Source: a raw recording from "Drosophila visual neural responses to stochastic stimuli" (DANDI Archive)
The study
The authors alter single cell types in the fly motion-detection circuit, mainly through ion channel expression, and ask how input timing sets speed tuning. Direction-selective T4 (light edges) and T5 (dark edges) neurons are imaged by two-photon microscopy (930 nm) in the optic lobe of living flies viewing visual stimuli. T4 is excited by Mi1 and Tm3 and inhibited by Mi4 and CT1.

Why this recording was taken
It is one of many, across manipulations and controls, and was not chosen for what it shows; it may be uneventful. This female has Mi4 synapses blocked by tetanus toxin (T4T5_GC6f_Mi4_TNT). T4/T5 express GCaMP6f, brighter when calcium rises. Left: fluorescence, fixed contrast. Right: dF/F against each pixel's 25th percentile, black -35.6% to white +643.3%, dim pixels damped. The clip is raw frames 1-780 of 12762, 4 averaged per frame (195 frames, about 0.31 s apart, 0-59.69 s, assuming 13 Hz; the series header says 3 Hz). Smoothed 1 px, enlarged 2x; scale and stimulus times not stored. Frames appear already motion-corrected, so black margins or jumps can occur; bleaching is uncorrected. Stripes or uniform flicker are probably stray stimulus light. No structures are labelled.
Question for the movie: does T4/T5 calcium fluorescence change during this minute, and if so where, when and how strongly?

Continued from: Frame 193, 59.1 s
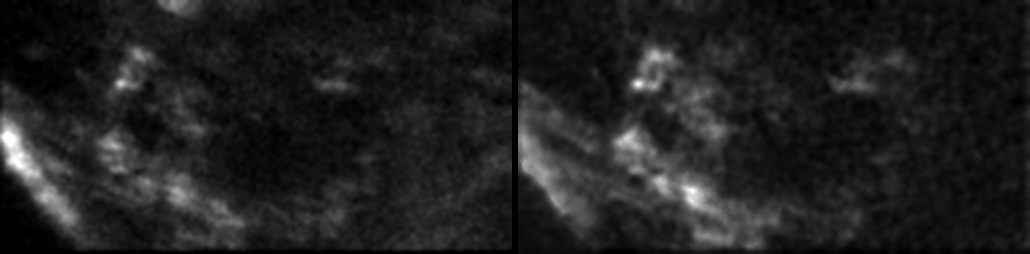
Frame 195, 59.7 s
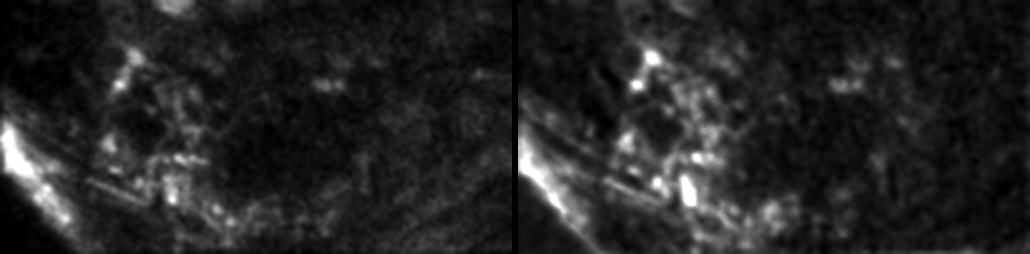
T4/T5 processes in both bands are still active as the clip ends, with the response continuing away from the edge band. By 59.7 s a cluster at the far end of the lower band has strengthened, while the patch nearest the edge band has shrunk, continuing the earlier advance. One lower punctum, the thick process that peaked at 9.2 s, stays in place and brightens to the top of the dF/F scale. The beaded process and the patch beside it also keep climbing.

Blurred patches resolve into fine branches in this last view, so focus adds to their apparent gain, but the averaged signals were already rising through the blurred moments before it. The sharper view shows a straight fibre from the edge-band side turning up toward a row of puncta, much as at 35.7 s, which again suits a neurite feeding an arbor, though overlap is possible.

Over the minute, T4/T5 calcium rises locally and severalfold. Responses near the edge band begin near 8, 33 and 57 s, and others farther away near 0.3, 23 and 47 s, so the whole sequence repeats about every 24.5 s. Other flies share that schedule, which makes visual drive very likely. An effect of silencing Mi4 cannot be judged from this clip.

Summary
T4 and T5 neurons compare inputs from neighbouring visual points to detect moving edges; T4 combines excitation from Mi1 and Tm3 with inhibition from Mi4 and CT1, and Mi4 is probably GABAergic and supplies about 6% of T4's input synapses (PMC5435463). Here Mi4 output is blocked, and GCaMP6f reports T4/T5 calcium.

Scattered processes far from the edge band rise at 0.3 s, then fall quiet by 5.5 s. From 8 s, processes near the edge band brighten severalfold, and by 11.4 s neighbours farther away are recruited. Most fade by 15.4 s, but a beaded process stays active until about 22 s. At 23-25 s the spot that opened the clip leads a second response far from the edge band. After a near-silent moment at 32 s the whole sequence repeats: both bands brighten near the edge band, activity advances away from it, the beaded process outlasts the rest to about 50 s, and the far spot leads again at 47 s. A third round begins near 57 s and continues at the end.

The repeat interval is about 24.5 s. Focus alternates about once a second, so fine fibres and branches sharpen and blur, but this is much faster than the responses.

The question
Answered for fluorescence. T4/T5 fluorescence changes clearly, in discrete processes of two bands and along the edge band. Averaged over the field, it peaks at 0.6, 11, 25, 35 and 49 s and is still rising at 59.7 s. Puncta reach or exceed the top of the scale (+643%), while much tissue stays near baseline.

Most of this is probably calcium. Rises persist when averaged over areas wide enough to ignore blur, sideways shifts are tiny, and uniform stray light would not be local. The edge band, which I had taken as a sign of depth movement, brightens from one end first; in the 8 s episode its peak travels along it from 9.5 to 11.7 s, and at 33 and 57 s it follows the first puncta. A small, stimulus-triggered depth shift cannot be excluded.

The stimulus is not stored, but five other flies, including an unmanipulated control, rise and fall on the same schedule, so visual drive is very likely. Any effect of silencing Mi4 cannot be established from these clips.

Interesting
1. The tissue repeats one sequence of places: near the edge band at about 8, 33 and 57 s, moving away from it, and from a far spot at 0.3, 23 and 47 s, handing over toward it. This could be edges crossing the columns in opposite directions in a 24.5 s stimulus cycle. Confidence is high for the recurrence and the visual drive, low for the edge directions. Align the full recording to stimulus times.

2. Processes on either side of the dark gap often rise together (24.0, 32.9, 57.2 s), and the same thin neurite crosses it at 8.6-9.2 and 33.8-35.7 s. They could be matching columns in two layers, or parts of single arbors. Confidence is moderate for the pairing, low for the anatomy. Label single T4 or T5 cells and image in volume.

3. A beaded process holds roughly 100-250% above baseline for more than ten seconds in both full cycles, yet sits at baseline between them, so high resting fluorescence is a poor explanation. Losing Mi4 inhibition could prolong a response, but no process this persistent appears in two other Mi4-silenced flies or in the control, whose overall signal nevertheless also stays raised in the same intervals. Lasting stimulation is therefore at least as likely. Confidence is low. Compare T4-only imaging between Mi4-silenced and control flies.

